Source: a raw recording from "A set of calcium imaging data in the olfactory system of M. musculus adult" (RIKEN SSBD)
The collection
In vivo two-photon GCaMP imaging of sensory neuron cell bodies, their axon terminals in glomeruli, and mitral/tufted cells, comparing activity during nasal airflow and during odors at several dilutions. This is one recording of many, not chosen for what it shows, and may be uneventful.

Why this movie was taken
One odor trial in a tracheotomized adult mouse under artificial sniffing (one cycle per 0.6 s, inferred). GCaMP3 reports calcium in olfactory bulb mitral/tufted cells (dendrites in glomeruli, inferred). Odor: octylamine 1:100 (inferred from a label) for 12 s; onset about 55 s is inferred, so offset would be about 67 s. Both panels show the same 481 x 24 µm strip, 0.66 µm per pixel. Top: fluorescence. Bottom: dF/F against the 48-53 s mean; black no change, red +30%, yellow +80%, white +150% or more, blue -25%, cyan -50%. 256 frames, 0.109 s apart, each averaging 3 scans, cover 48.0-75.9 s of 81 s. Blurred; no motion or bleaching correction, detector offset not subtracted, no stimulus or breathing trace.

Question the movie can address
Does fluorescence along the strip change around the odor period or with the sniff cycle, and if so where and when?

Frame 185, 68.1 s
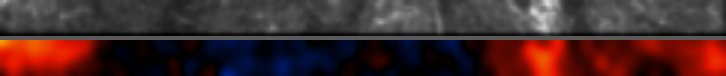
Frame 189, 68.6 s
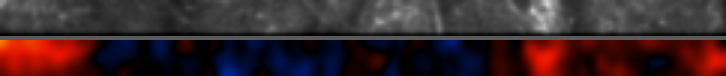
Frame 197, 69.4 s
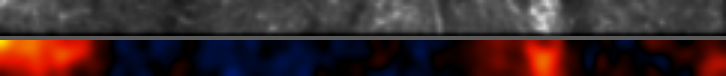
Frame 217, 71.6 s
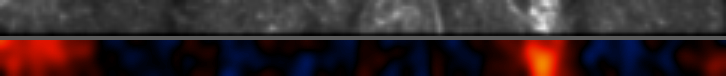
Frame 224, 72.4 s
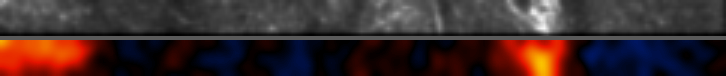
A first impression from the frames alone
Sniff-rate pulses outlast the inferred odor by nearly 9 s in one glomerulus. Seen: the flank's mitral/tufted dendrites pulse about every 0.6 s from 68.1 s, reaching 40-60% above baseline until about 72.5 s, then 30-40%, with deeper troughs by 75.9 s. No clear pulse appeared there in clean air before the odor. The first glomerulus next to it is silent, and the past-tuft neuropil has shut down. Inference: octylamine held in mucus or tubing may still drive a high-affinity receptor, or the odor may have left this glomerulus sensitized to airflow. Movement is unlikely because the silent neighbors lack the rhythm.

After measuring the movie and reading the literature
Glomerulus keeps pulsing with each sniff after odor
In four of four repeats of one odor in one field, a patch of the mouse smell center kept brightening with each artificial sniff for at least eight seconds after the presumed end of the odor, with one weakened beat at the switch, while its neighbor fell silent and another patch farther along also pulsed more strongly than in clean air.

The decisive tests, an odor trace and stopped airflow, cannot be run on these files, so the cause stays open. What is seen is firm: in 4 of 4 trials of one odor and field, one patch keeps pulsing with the artificial sniff after the presumed end of octylamine.

Mitral and tufted cells carry the output of each glomerulus. Their calcium can follow the sniff because each sniff brings odor, or because moving air itself excites the nose. In the outer flank, 13 beats at 0.602 s run from 68 s to the end of the clip, with peaks mostly of 56-69% that fall to about 40%. Sniff-rate amplitude is 10.7-12.4% after the odor and 0.0-1.6% before it, and about as large as late in the odor. The adjacent first responder and the strong right neuropil fall nearly or wholly silent. Movement is far below a pixel, and three-scan averaging cannot confine a rhythm to two regions.

The reader's account needs two changes. A second region, beside the bright tuft, pulses 3.4-5.6 times harder than in clean air, 4 of 4. And one beat at offset is weakened, 4 of 4, before a large one. Part of that weakening is the falling baseline: simulated uninterrupted beats also shrink, and a sinusoid fit shows a drop in only two trials. Removing calcium decay leaves drive at the gap well below the next beat in all four, and the simulation does not give the rebound.

Lingering octylamine on a sensitive receptor is my narrow choice (42%). The rhythm is about 15 times its pooled clean-air level and wanes over seconds. Against it, the strongest responder shuts quickly, the flank glomerulus was slow to build, and tails shrink over trials. A phase delay that I first counted in favor did not survive: the second region shifts as much, and the drift began during odor. The close rival (40%) is that odor leaves the bulb more responsive to plain airflow. The second region fits this better, and the flank has a faint clean-air rhythm at a similar phase, though silent regions show one nearly as large. Both may operate.

Slow, glomerulus-specific signals after odor are known (PMC8059884, opened); an afterimage and persistent mitral discharge are reported in papers that I could not open. The probable source, Iwata et al. 2017, was not open either. Left as new, in what I read, are the weakened beat with rebound and the gained airflow rhythm.

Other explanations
1. Odor leaves the bulb more responsive to plain airflow (about 40%). For: EF has a clean-air rhythm and pulses 3.4-5.6 times harder after the odor in 4/4 trials at nearly the same pooled phase (-99 before, -94/-87 degrees after). A's faint pooled clean-air rhythm has a similar phase (-105). The tuft F and suppressed C drift slowly after offset. Against: A's clean-air rhythm is so weak that a roughly 15-fold gain is needed, and it may be only background shared with B and C. A after the odor is about 40 degrees later than EF.
2. Odor still on, the inferred offset being wrong (about 8%). No stimulus trace exists, but A, B, F and G all change at about 67-68.5 s, some 12 s after onset, in every trial.
3. Calcium or sensor decay only (under 2%). It cannot make 13 fresh beats; G and B decay within about 1-2 s with the same sensor.
4. Movement, focus or light artefact (under 3%). Image shift is negligible and adjacent B and C lack the rhythm.
5. Averaging, display or neuropil spread (about 5%). Three-scan averaging at 0.109 s gives 5-6 samples per sniff and cannot create a rhythm confined to A and EF; out-of-focus light could mix neighboring structures, so 'glomerulus' and 'dendrite' are inferred labels.
6. For the weakened beat alone: the falling baseline explains part of it, and a brief airflow change at valve closing is possible (about 15%), since EF's beat is also weak in trials 11 and 12.

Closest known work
Nearest opened: PMC8059884. Glutamate onto mouse mitral/tufted dendrites includes inhalation-linked transients and, in some glomeruli, prolonged increases returning slowly after odor offset. Same: post-odor signal that depends on glomerulus and odor. Differs: 2-4 s odors; no weakened beat at offset or post-odor gain of an airflow rhythm in the passages read. What is left as new: those two details, for one odor and field.
PMC3761593 (Patterson et al. 2013, odor 'afterimage' in the olfactory bulb; tried, not open; title via): same kind; details not checked.
Matsumoto et al. 2009, odor-induced persistent discharge of mitral cells (reference only): same kind; not checked.
PMC3578271 (opened): transient OFF responses in 3% of responding juxtaglomerular cells and 2% of glomerular regions. Differs: A is excited during odor and its tail is sniff-paced.
PMC6397952 (opened): some mitral/tufted cells respond to concentration decrements. Related to the weakened beat; awake recordings, small steps.
PMC7378796 (opened): sniff-locking without odor. Differs: no after-odor change in the passages read.
PMC13116878 (opened): cites airflow-driven sensory responses in about half of glomeruli. Background for EF.
PMC9352350 (opened): amine-selective putative TAAR glomeruli; no post-odor finding in the passages read.
PMC6056506 (opened): TAARs set amine thresholds; behavior.
PMC4585128, PMC8127944, PMC5890244, PMC11908152: opened; nothing on post-odor activity in the terms searched.

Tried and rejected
Phase delay at offset as evidence for weaker drive: withdrawn, because EF shifts as much and A drifts before offset. A wholly skipped sniff: narrowed to a weakened beat, because falling baseline flattens beats and the sinusoid fit shows a drop in only 2 of 4 trials. Total absence of a clean-air rhythm in A: not held. Duplicate frames, saturation, baseline drift and motion rejected; first registration script failed and was rerun. Noise rejected by shuffles; the same kind of amplitude measure finds G's rhythm during odor at about 20%. Odor build-up across trials not supported. Pure decay rejected. Source-paper search failed.

